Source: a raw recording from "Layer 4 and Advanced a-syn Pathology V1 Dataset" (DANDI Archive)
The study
Alpha-synuclein preformed fibrils, which seed Lewy-like aggregates, were injected into mouse primary visual cortex (V1), and neuronal calcium was imaged there in vivo months later. The file does not say whether this mouse got fibrils or was a control.

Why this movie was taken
It is one of many runs collected to follow V1 activity, here in a live Scnn1a-Cre:GCaMP8s mouse 4 months after injection. It was not chosen for what it shows and may be uneventful. The run is labelled DG, read as drifting gratings; stimulus times are not stored. Two-photon imaging of GCaMP8s, targeted mainly to layer 4 excitatory neurons; it brightens when they fire and does not label aggregates. Left: fluorescence, fixed contrast. Right: the same field as dF/F against each pixel's 30th percentile in this clip, 0% (black) to +56% (white); fine speckle is noise and embossed edges are tissue motion. The clip covers 0 to 59.6 s in 150 frames, 0.4 s apart, each averaging 4 raw frames (raw frames 128-727 of 1500, 10 Hz). Frames were rigidly aligned (largest shift 6 px), resized and smoothed; bleaching was not corrected. Scale not recorded; the picture may be rotated or mirrored.

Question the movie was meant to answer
Which cells in this field, if any, change in GCaMP8s fluorescence during the visual stimulation run, when, and are changes shared between cells?

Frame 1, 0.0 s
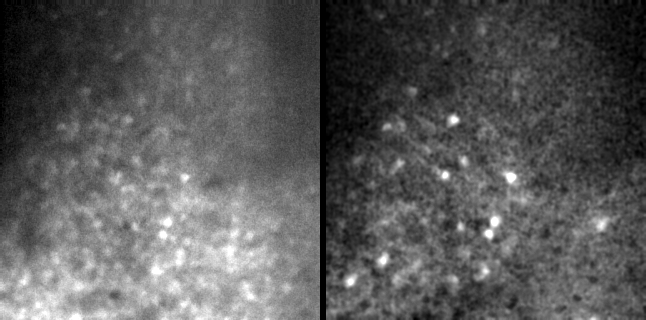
The field is a patch of V1 in a living mouse, with GCaMP8s mainly in layer 4 excitatory neurons. These cells receive thalamic input carrying retinal signals, excite one another and project largely to layer 2/3, while local inhibition limits their firing. Spikes open voltage-gated calcium channels; calcium binds the sensor, which brightens within tens of milliseconds and dims over a fraction of a second or more, so each 0.4 s frame blurs individual spikes into bursts. In mouse layer 4, about 90% of neurons respond to gratings, but each favours some directions over others (PMC7092962), so the leading group should change with the stimulus. Fibril-seeded pathology could alter that activity, but this mouse's treatment is unknown and aggregates are unlabelled.

The clip opens about 13 s into the recording, with the network already active. Eight or nine scattered somata reach the +56% ceiling, including two close neighbours lit together, and about ten others are clearly raised; most other labelled cells stay near baseline. Weak diffuse elevation between somata may reflect neuropil activity, though noise and uncorrected bleaching could also raise this first frame. The dim flanks are probably vessel shadow or uneven expression or illumination, so silence there is hard to judge. One frame cannot separate grating responses from spontaneous firing.

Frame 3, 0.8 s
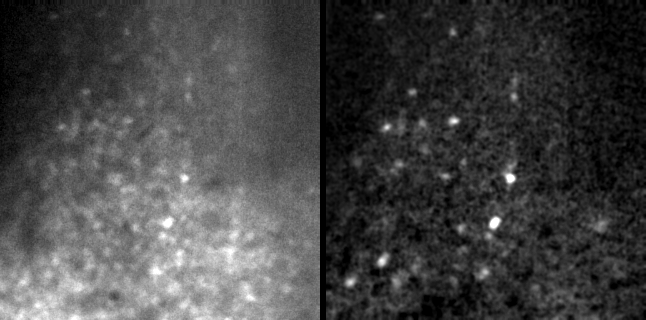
The active group is splitting up: some neurons have stopped firing or slowed while others keep going. In the neighbouring pair, one soma fades from the ceiling to about +31% within 0.8 s, the decline expected as calcium is cleared and GCaMP8s releases it. Its partner stays at the ceiling and loses only about 3% of its raw brightness while the field around it dims by about 8%, so it is probably still spiking. Their shared onset, if there was one, did not mean shared duration; differences in tuning, input or inhibition could explain this. Another strongly lit cell fades similarly, whereas the isolated saturated neuron stays high. A few small spots in the upper field become clearer, suggesting weak recruitment.

The diffuse signal between somata also falls over both steps, probably as activity in dendrites and axons subsides after a broader event. Bleaching, which I raised earlier, is less likely to cause so quick a drop 13 s into recording, but axial tissue motion could contribute. Without stimulus times, a grating ending remains only a guess.

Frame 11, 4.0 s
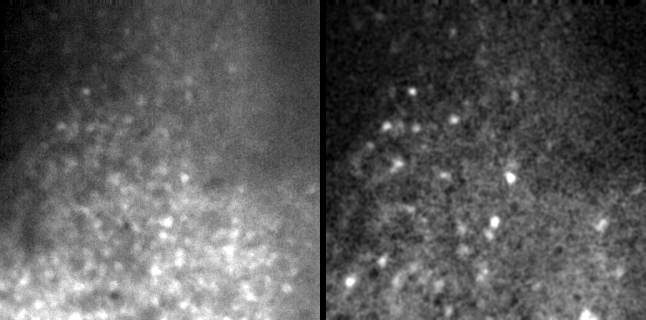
A second, partly shared burst of activity passes through the network. The diffuse signal wanes to 1.6 s and begins to recover by 2.0 s. By 2.4 s several separated neurons brighten together: an upper-left cell, one in the lower-left corner and one at the lower edge, the last two reaching the ceiling. Other cells join more slowly; an upper-left neuron climbs until about 3.6 s, another flares at 2.8-3.2 s and fades, and an upper-central one flickers at 3.2 s. This fits common input reaching cells with different tuning, excitability or local inhibition.

The two persistent central neurons dim at 1.6-2.0 s and recover by 2.4 s, in step with the burst, so they probably share its drive. By 4.0 s the isolated one has slipped back somewhat, while the one with the close neighbour is about as bright as at 0.8 s. Its previously faded neighbour partly recovers, so their activity is only loosely coupled.

Diffuse signal also rises and remains raised, especially in the lower field, probably reflecting neuropil activity. This rebound argues against bleaching for the earlier fall, but axial motion may contribute. A new grating or a spontaneous or arousal-linked event could explain the burst.

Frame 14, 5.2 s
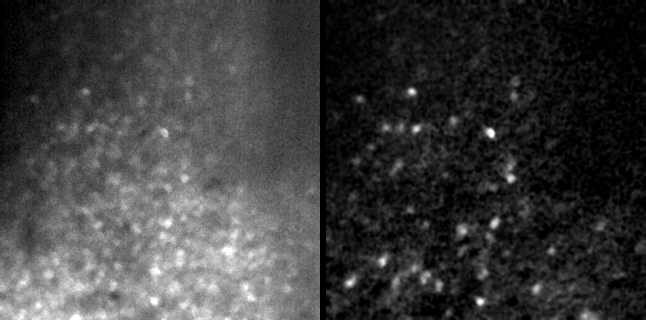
The network's shared activity subsides while firing passes to a different set of neurons. The diffuse signal holds until about 4.4 s, then falls steeply by 5.2 s, even across the dim right flank. This suggests that activity in dendrites and axons has declined; axial motion could contribute, but it would not easily explain new cells brightening during the fall.

At 4.4 s several somata in the lower field and one in the upper-left cluster light up. An upper-central neuron silent at 4.4 s appears at 4.8 s and saturates by 5.2 s, also standing out in raw fluorescence, so it is probably bursting. Meanwhile the lower-edge cell and both persistent central neurons weaken. The close neighbour peaks at 4.4 s, then fades. Some apparent somatic fading reflects loss of overlapping neuropil light.

A grating changing direction could produce this handover between differently tuned cells, but so could spontaneous reorganisation.

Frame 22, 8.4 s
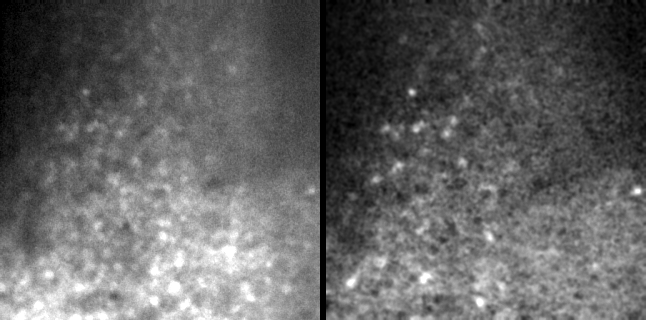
The network first quiets, then a broad rise in activity begins. The upper-central neuron's burst ends: its signal drops well below the ceiling by 6.4 s, and most active central and lower-right cells fade by 7.2 s. Firing on the left outlasts this. An upper-left neuron peaks at 6.4-6.8 s, alongside a cell in the cluster below it and a newly lit lower-left soma, then all three decline. Their overlapping peaks suggest shared drive, though neighbouring cells do not all join.

Diffuse signal reaches a low near 7.2 s, rises by 8.0 s and climbs steeply by 8.4 s, mostly in the lower right. Synchronous activity in dendrites and axons is the likeliest cause, perhaps driven by a new grating or arousal. However, few somata brighten in step: a right-edge neuron lights by 8.0 s, and a few lower-field cells strengthen at 8.4 s. Faint ring- and line-like contours also appear, so axial motion may contribute, and faded somata are now harder to judge against the glow.

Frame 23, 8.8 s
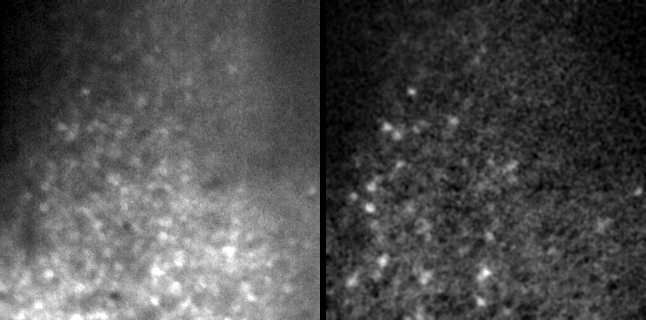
The broad glow collapses within one 0.4 s step, while a few neurons fire more strongly against it. Diffuse signal falls most in the lower right, and the ring- and line-like contours vanish with it. GCaMP8s can dim this fast when synchronous activity in dendrites and axons stops. The tissue's fine pattern is no less typical at 8.4 s than after the collapse, so a change of plane is a weak explanation. Broad highs have now come at 0, 4.0-4.4 and 8.4 s, about 4 s apart, which suggests a regularly repeated drive such as successive gratings.

Somatic activity is regrouping rather than simply ending. A lower-central neuron barely distinct before reaches the ceiling and is brighter in raw fluorescence, so it is probably bursting. On the left, a soma at the field's flank lights up sharply and two adjacent cells in the upper-left cluster strengthen, while their neighbours toward the centre fade. The right-edge neuron also dims, beyond what the lost glow alone would probably explain. Differently tuned cells could account for this exchange; the upper-left isolated cell stays active throughout.

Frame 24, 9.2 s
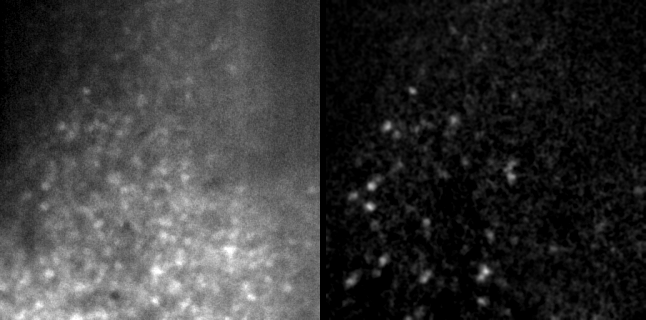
The network's diffuse activity drops further, leaving a sparse set of neurons still active. Between somata, the signal falls to or below its own baseline across most of the field, lowest in the centre and lower field, so the decline that began at 8.8 s has passed the earlier glow and is not just its end. Synchronous dendritic and axonal activity has probably stopped, perhaps as shared drive ended or inhibition rose; a further axial shift could also lower the whole field.

Most lit somata, including the left-hand column and the lower-central neuron, keep their places but dim, which partly reflects lost neuropil light. Two cells run against the fall: the lower member of a centre-right pair brightens, also standing out in raw fluorescence, and a small lower-left-of-centre soma emerges. Both are probably firing more. In the upper-left cluster, one neighbour fades much more than the other, and the right-edge neuron nearly disappears, so offsets remain cell-specific.

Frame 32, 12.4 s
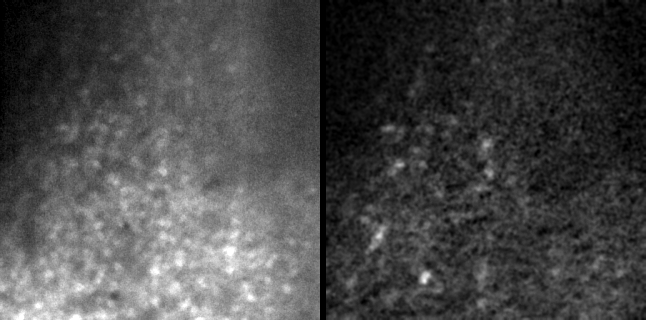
A new group of neurons brightens together early in this interval, then activity passes between cells with separate time courses. At 10.0 s, four separated somata rise at once in the upper and central field: one just above and toward the centre from the fading centre-right pair, one left of centre and two farther up. The diffuse signal barely changes then, so shared drive to these cells is more likely than spreading neuropil light. They fade over about a second, as does the left-hand column. The lower-central neuron outlasts them, fading after about 11.2 s, as a soma to its left climbs by 10.8-11.2 s and stays bright, probably from continued firing. Differences in tuning or recurrent input could stagger these responses.

An elongated, partly branched signal forms in the lower left by 11.2 s and persists. It could be calcium in a dendrite or in closely spaced somata, but a tissue edge exposed by motion is also plausible.

Diffuse signal dips by 11.2 s, then rises to 12.4 s, with fine horizontal streaks and blurrier somata. Some motion within that frame is likely, but the rise comes 4 s after the one at 8.4 s and so continues the earlier spacing.

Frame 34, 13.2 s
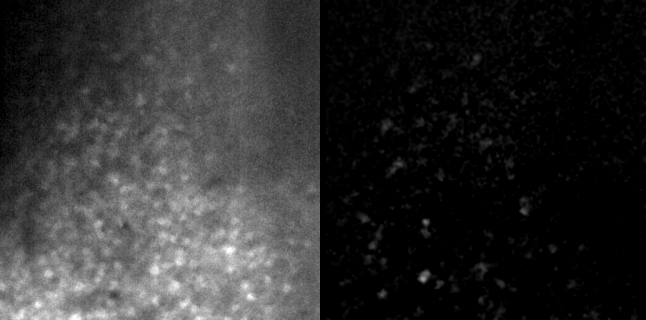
A new group of neurons fires together before the whole field abruptly dims. At 12.8 s two stacked somata left of centre, a centre-right cell, an upper-central cell and a lower-left soma brighten within one 0.4 s step, while two central cells lit at 12.4 s fade. Such separated, near-simultaneous onsets suggest shared drive to similarly tuned cells. The horizontal streaks of 12.4 s largely disappear, so motion is a weaker explanation for these compact signals. The persistent lower soma stays bright throughout, and the elongated lower-left signal breaks into spots, now favouring closely spaced somata over one dendrite.

By 13.2 s fluorescence has fallen by about 10% in 0.4 s, to below baseline across most of the field, including the dim right flank. The fine pattern of the tissue is unchanged, so a shift of plane is unlikely. Lows have now come at 1.6, 5.2, 9.2 and 13.2 s, close to 4 s apart, each after a broad high. That fits neuropil activity paced by a repeating stimulus and falling back between presentations, though blood-volume changes locked to the same stimulus could add to it. The newly lit cells remain faintly visible in place, so their dimming does not show that firing stopped.

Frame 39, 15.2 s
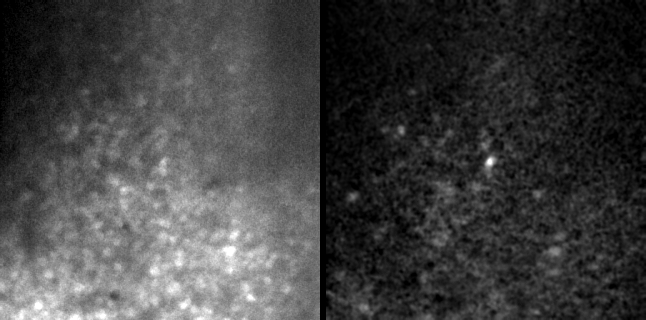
The network settles into sparse firing, with one central neuron taking over as the most active cell. Between 13.2 and 14.0 s the field-wide dip reverses, but most of the group that fired together at 12.8 s does not reappear as the background recovers. Those cells have therefore probably stopped or slowed, although a changed focal plane could also hide them. The persistent lower soma fades more gradually and is lost in the background by 14.8 s, ending a long active period.

At 14.4 s two nearby central neurons and an upper-left cell emerge together, perhaps through shared input. One central neuron climbs steadily to near the ceiling by 15.2 s and stands out in raw fluorescence, probably accumulating calcium from continued spiking. Its neighbour and the upper-left cell weaken by 15.2 s, so their responses diverge within a second. A lower-right soma also strengthens from 14.8 s. Without broad neuropil elevation, this looks like cell-specific drive, whether from gratings or spontaneous.

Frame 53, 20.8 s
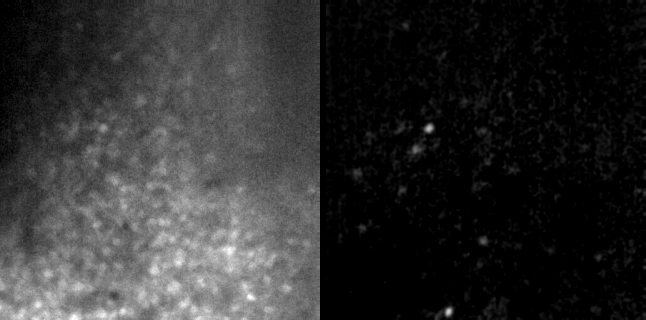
Firing passes from one central neuron to its neighbours and then to a scattered set of cells, before the whole field dims. The central neuron saturates at 16.0 s, then declines and is nearly gone by 18.8 s, probably as spiking slows and calcium is cleared. A distant lower-left neuron is at the ceiling over much the same time, from 16.0 to 16.8 s, and fades more slowly. By 17.2 s somata just above and below the central one have joined; the lower one fades, while the upper one, the same upper-central neuron that burst at 5.2 s, remains bright through 19.2 s. At 17.6 s four separated upper-field neurons appear together, suggesting shared input, and by 18.8 s a lower-central and a lower-edge neuron light up. Tuning or recurrent excitation could produce this staggering.

The tissue moves within frames at 19.6-20.0 s, blurring the image strongly, so the diffuse signal then is a poor guide to neuropil activity. One upper-left neuron peaks at the ceiling at 20.4 s, when the field is already dimming and the image is sharpening again, so it has almost certainly spiked. By 20.8 s it has begun to fade and nearly the whole field is below baseline, as at 13.2 s. The tissue pattern stays sharp and typical at this low, so diffuse activity falling back is more likely than a shifted plane. The lower-edge cell stays bright.

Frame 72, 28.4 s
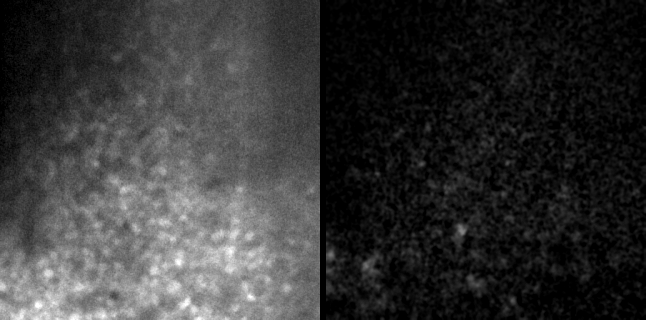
Sparse firing by single neurons gives way to a brief shared burst, which has mostly ended by 28.4 s. One lower-central neuron gains about a fifth of its raw brightness in a single step at 21.2 s, reaches the ceiling at 21.6 s and stays bright at 22.0 s while the field around it dims further, so it is almost certainly spiking. By 23.2 s it has faded while the background recovers, so the fall reflects calcium clearance, not field dimming. An upper-field neuron that was lit at 17.6 s peaks again at 23.6 s, with an upper-left cell; it remains visible through a second field-wide dip at 24.8-25.2 s.

Between 26.0 and 27.2 s, several separated somata brighten, most strongly one in the lower right and two touching cells in the lower centre. Two of the upper-field neurons that fired together at 17.6 s return in this burst, so their partnership is probably more than chance, as similarly tuned cells would show. By 28.4 s only one of the touching pair and weak lower-left signals stand out, so offsets again differ.

The dips keep near the earlier 4 s spacing and the tissue pattern does not change in them, which favours diffuse activity paced by the stimulus. Vessel dilation, with blood absorbing more light, could contribute.

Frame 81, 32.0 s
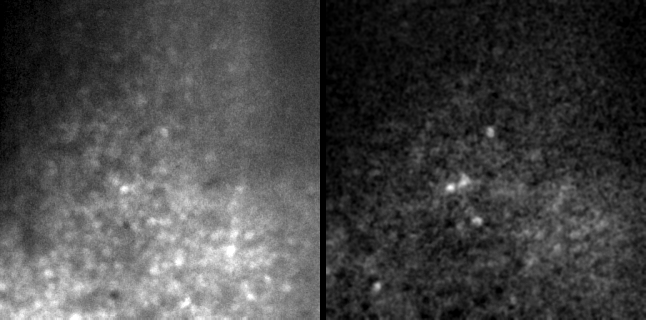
The network passes from near-silence to a new localized burst, with four somata active near the field's centre by 32.0 s. From 28.8 to 29.6 s almost every cell falls to or below baseline, including the last active one of the touching pair. Firing has probably waned; this low comes 4 s after the one at 25.2 s, with the tissue pattern unchanged, so it fits the same paced fall in diffuse signal.

A lower-left soma reappears first, strengthens sharply at 31.2 s, then weakens by 32.0 s even as the background rises, so its decline probably reflects calcium clearance. A weak signal near the centre from about 30.4 s gives way to two bright adjacent somata, with one cell above and one below them. The cell above is the upper-central neuron that was active at 5.2 s and 17.2-19.2 s. Their compact signals, two also standing out in raw fluorescence, suggest bursts from shared input or local excitation.

The oblique streak at 31.2 s could be a dendritic calcium event. It shrinks to a spot at 31.6 s and is gone at 32.0 s, and the image is not blurred at either end, so a shifted plane is only a weaker alternative. The lower-right glow at 32.0 s may therefore be neuropil activity.

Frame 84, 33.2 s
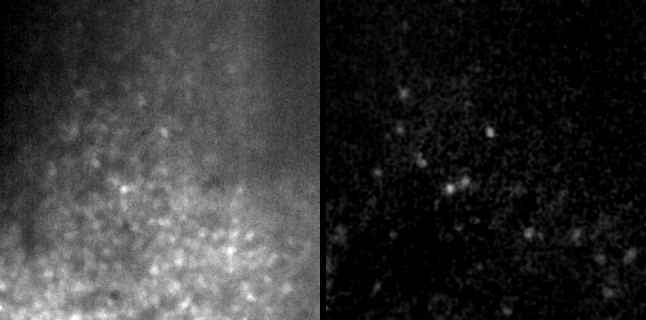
The central burst persists but is thinning out, while a second scattered group of neurons starts to brighten. The upper neuron and the left member of the adjacent pair strengthen, staying bright through 32.8 s and standing out in raw fluorescence, so both probably keep spiking. The pair's other member is weaker, and the cell below fades steadily from 32.4 s and is nearly gone by 33.2 s. These four cells overlapped in activity but did not stop together, as in earlier bursts.

From 32.8 s a few left-hand somata and two lower-right ones emerge, and by 33.2 s more appear in both regions even as the field falls below baseline. Some of the left-hand cells also lit in the burst of 26-27 s, one of them at 17.6 s as well. Neuropil light cannot explain signals that rise against a falling field, so shared drive to a recurring group is plausible. The tissue moved at 32.4 s, blurring that frame, so some somata may only have become clearer as it settled. The surviving central cells' dimming at 33.2 s does not show that their firing slowed.

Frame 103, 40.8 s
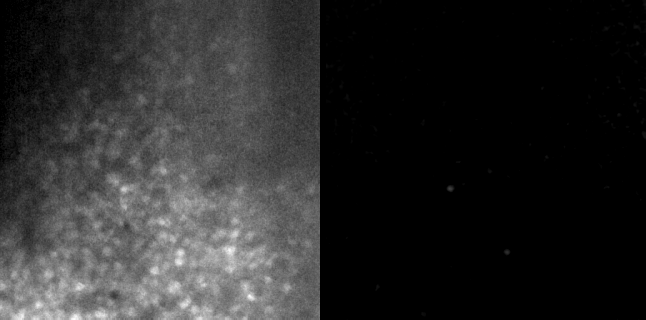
One central neuron keeps returning to strong activity while its partners change, through repeated field-wide dips. By 34.4 s the left member of the adjacent pair brightens to near the ceiling, while the upper neuron of that burst fades even as the background recovers, so its firing has probably slowed. Some scattered left-hand and lower-right somata remain lit after that recovery, favouring real activity over a focal shift; most are gone by 35.6 s.

At 36.8 s, as another dip begins, the pair is barely visible. A lower-central neuron lights at 37.6 s, joined by the lower-left cell that fired at 31.2 s, and by 38.4 s the left member is bright again. At 38.8 s a soma above the pair joins and peaks at 39.2 s, after the right member has faded, consistent with differently tuned or separately inhibited neighbours.

At 40.8 s fluorescence drops almost everywhere, as at 33.2 and 37.2 s. The left member and lower-central neuron still stand out, so their calcium probably remains raised. Raw somata keep their places and sharpness, so the plane has not visibly shifted; a fall in diffuse activity, perhaps with more blood absorbing light, is likelier. Network silence cannot be inferred.

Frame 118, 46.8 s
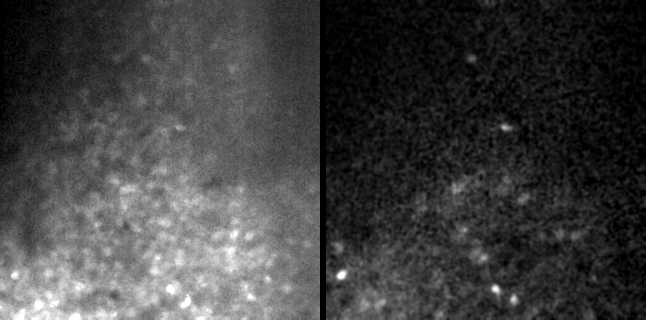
The network falls back to weak, scattered firing, then a new separated group bursts together. By 41.6 s the left member of the central pair and the lower-central neuron stay faint even as the background recovers, so their calcium has probably been cleared. A soma above and to the right of the pair shows briefly, then the recurring lower-left one peaks at 42.4 s, but by 44.0 s no cell clearly stands out. Another field-wide dip follows at 44.8 s, 4 s after the last.

At 45.6 s an upper-central neuron, beside but distinct from the one that burst earlier, brightens with a cell near the left edge and several lower-central cells, while the lower right stays below baseline. By 46.8 s the left-edge cell and one lower-central cell saturate, with a close neighbour and an upper-field neuron newly lit; several stand out in raw fluorescence, so bursting from shared input is likely.

Diffuse signal rises too, especially lower left. Tissue landmarks hold their positions, so neuropil activity is the likelier source.

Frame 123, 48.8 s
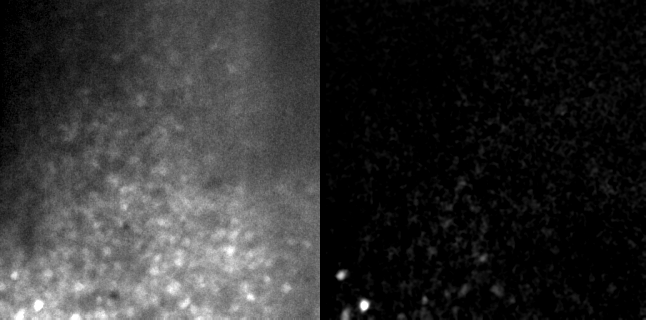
The shared burst collapses to a few neurons at the lower-left edge of the field, where firing also starts anew. The upper-field and upper-central neurons fade first, by 47.2 s. The bright lower-central cell and its neighbour follow, much weaker by 48.0 s, so calcium clearance after spiking slows probably explains much of their loss. A patch left of centre outlasts the upper cells, strongest at 46.8-47.6 s; it overlies the central pair active at 32-40 s, but its loose outline could be neuropil as easily as those somata.

By 47.6 s a lower-left soma, the one active at 16 s, jumps to the ceiling with a close neighbour just below it, a near-simultaneous onset that suggests shared input or local excitation. The neighbour weakens by 48.8 s, while the first soma and the left-edge cell remain bright here and in raw fluorescence, probably from continued spiking.

Diffuse signal sinks below baseline almost everywhere by 48.8 s. The tissue pattern is unchanged, so fading neuropil activity is the likelier cause, perhaps with absorption by blood; weaker firing could still be hidden.

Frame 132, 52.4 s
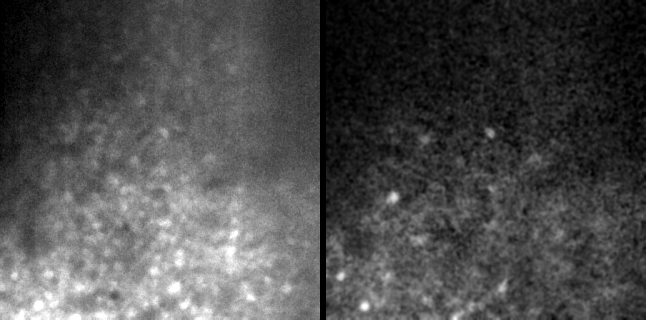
Firing continues in a few lower-field neurons through a field-wide dip, then a separated group begins a new burst. At 49.2 s, as the dip deepens, the lower-central soma of the previous burst lights again with its weaker neighbour. Lost background light cannot produce that rise, so it is probably spiking; it weakens sharply by 50.8 s. This pair shares its returns, unlike most neighbours seen so far.

The long-active left-edge and lower-left neurons stay bright to about 50.4 s, then weaken. The left-edge cell is faint at 52.0 s although the background has recovered, so its firing has probably slowed while calcium is cleared. The lower-left soma declines less.

By 52.4 s, a left-of-centre soma brightens sharply within 0.4 s, alongside weaker cells nearby and the upper-central neuron that burst at 5, 17-19 and 32-34 s. Shared input to similarly tuned neurons could explain this, whether from a grating or spontaneous. Diffuse signal also rises, mostly in the lower half, while the tissue holds its position, so synchronous neuropil activity is likely. An elongated lower-central signal appears with it.

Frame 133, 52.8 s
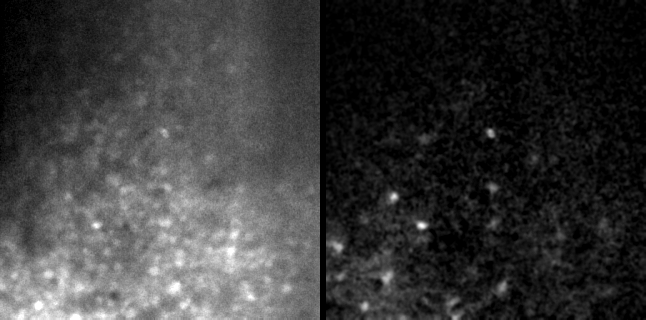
The burst that began at 52.4 s is sharpening into a compact group, with new neurons joining as the diffuse signal collapses. One soma left of centre jumps from background to near the ceiling in a single 0.4 s step and stands out in raw fluorescence, so it has almost certainly just burst. It lies just above a weaker source that fades, and other cells hold position, so this is a second neuron rather than a displaced one.

The left-of-centre and upper-central somata from 52.4 s stay bright, a central soma strengthens, and two lower-left signals brighten, while two other lower-left somata weaken. Staggered recruitment of similarly tuned cells through shared or recurrent input would fit.

The elongated lower-central signal also survives the collapse, favouring calcium in a cell, perhaps a soma with its dendrite. The diffuse fall, about 8% in 0.4 s, is fast but within reach of GCaMP8s as neuropil activity stops, and the tissue pattern hardly changes.

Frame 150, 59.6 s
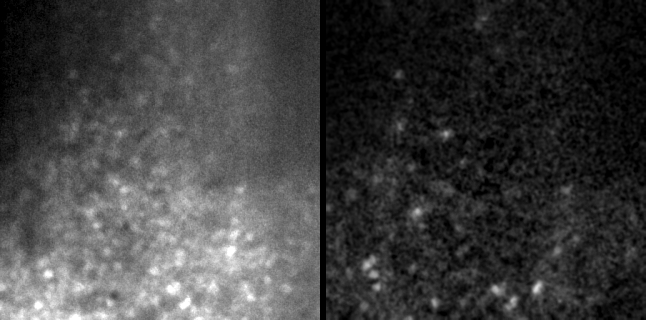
The 52.8 s burst wanes, two lower-left neighbours take over while most of the field stays dim, and a new scattered group is active as the clip ends. By 54.0 s the burst's cells are faint, but the dim field hides how much their firing slowed. By 55.2 s the upper-central neuron is bright again and the lower member of the lower-left pair saturates, also standing out in raw fluorescence. The upper-central cell rises against a dim background. Around the lower-left pair the diffuse signal is raised by up to about 8% while the lower right is near baseline, so a local neuropil event may accompany their firing, though it is far smaller than the somatic signal.

The pair then fades gradually. At 59.6 s the background has recovered, yet the lower member stays far below its peak and the upper-central neuron is absent, consistent with calcium clearance. The soma just above the sharp 52.8 s burster is now the brighter of those two, while separated upper-left and lower-edge cells are lit.

Throughout the clip, neurons share some onsets but seldom offsets, and some return together in several bursts, suggesting common drive shaped by cell-specific tuning or inhibition. Far fewer cells are active than in the opening seconds. Without stimulus times, grating responses of single cells remain unproven.

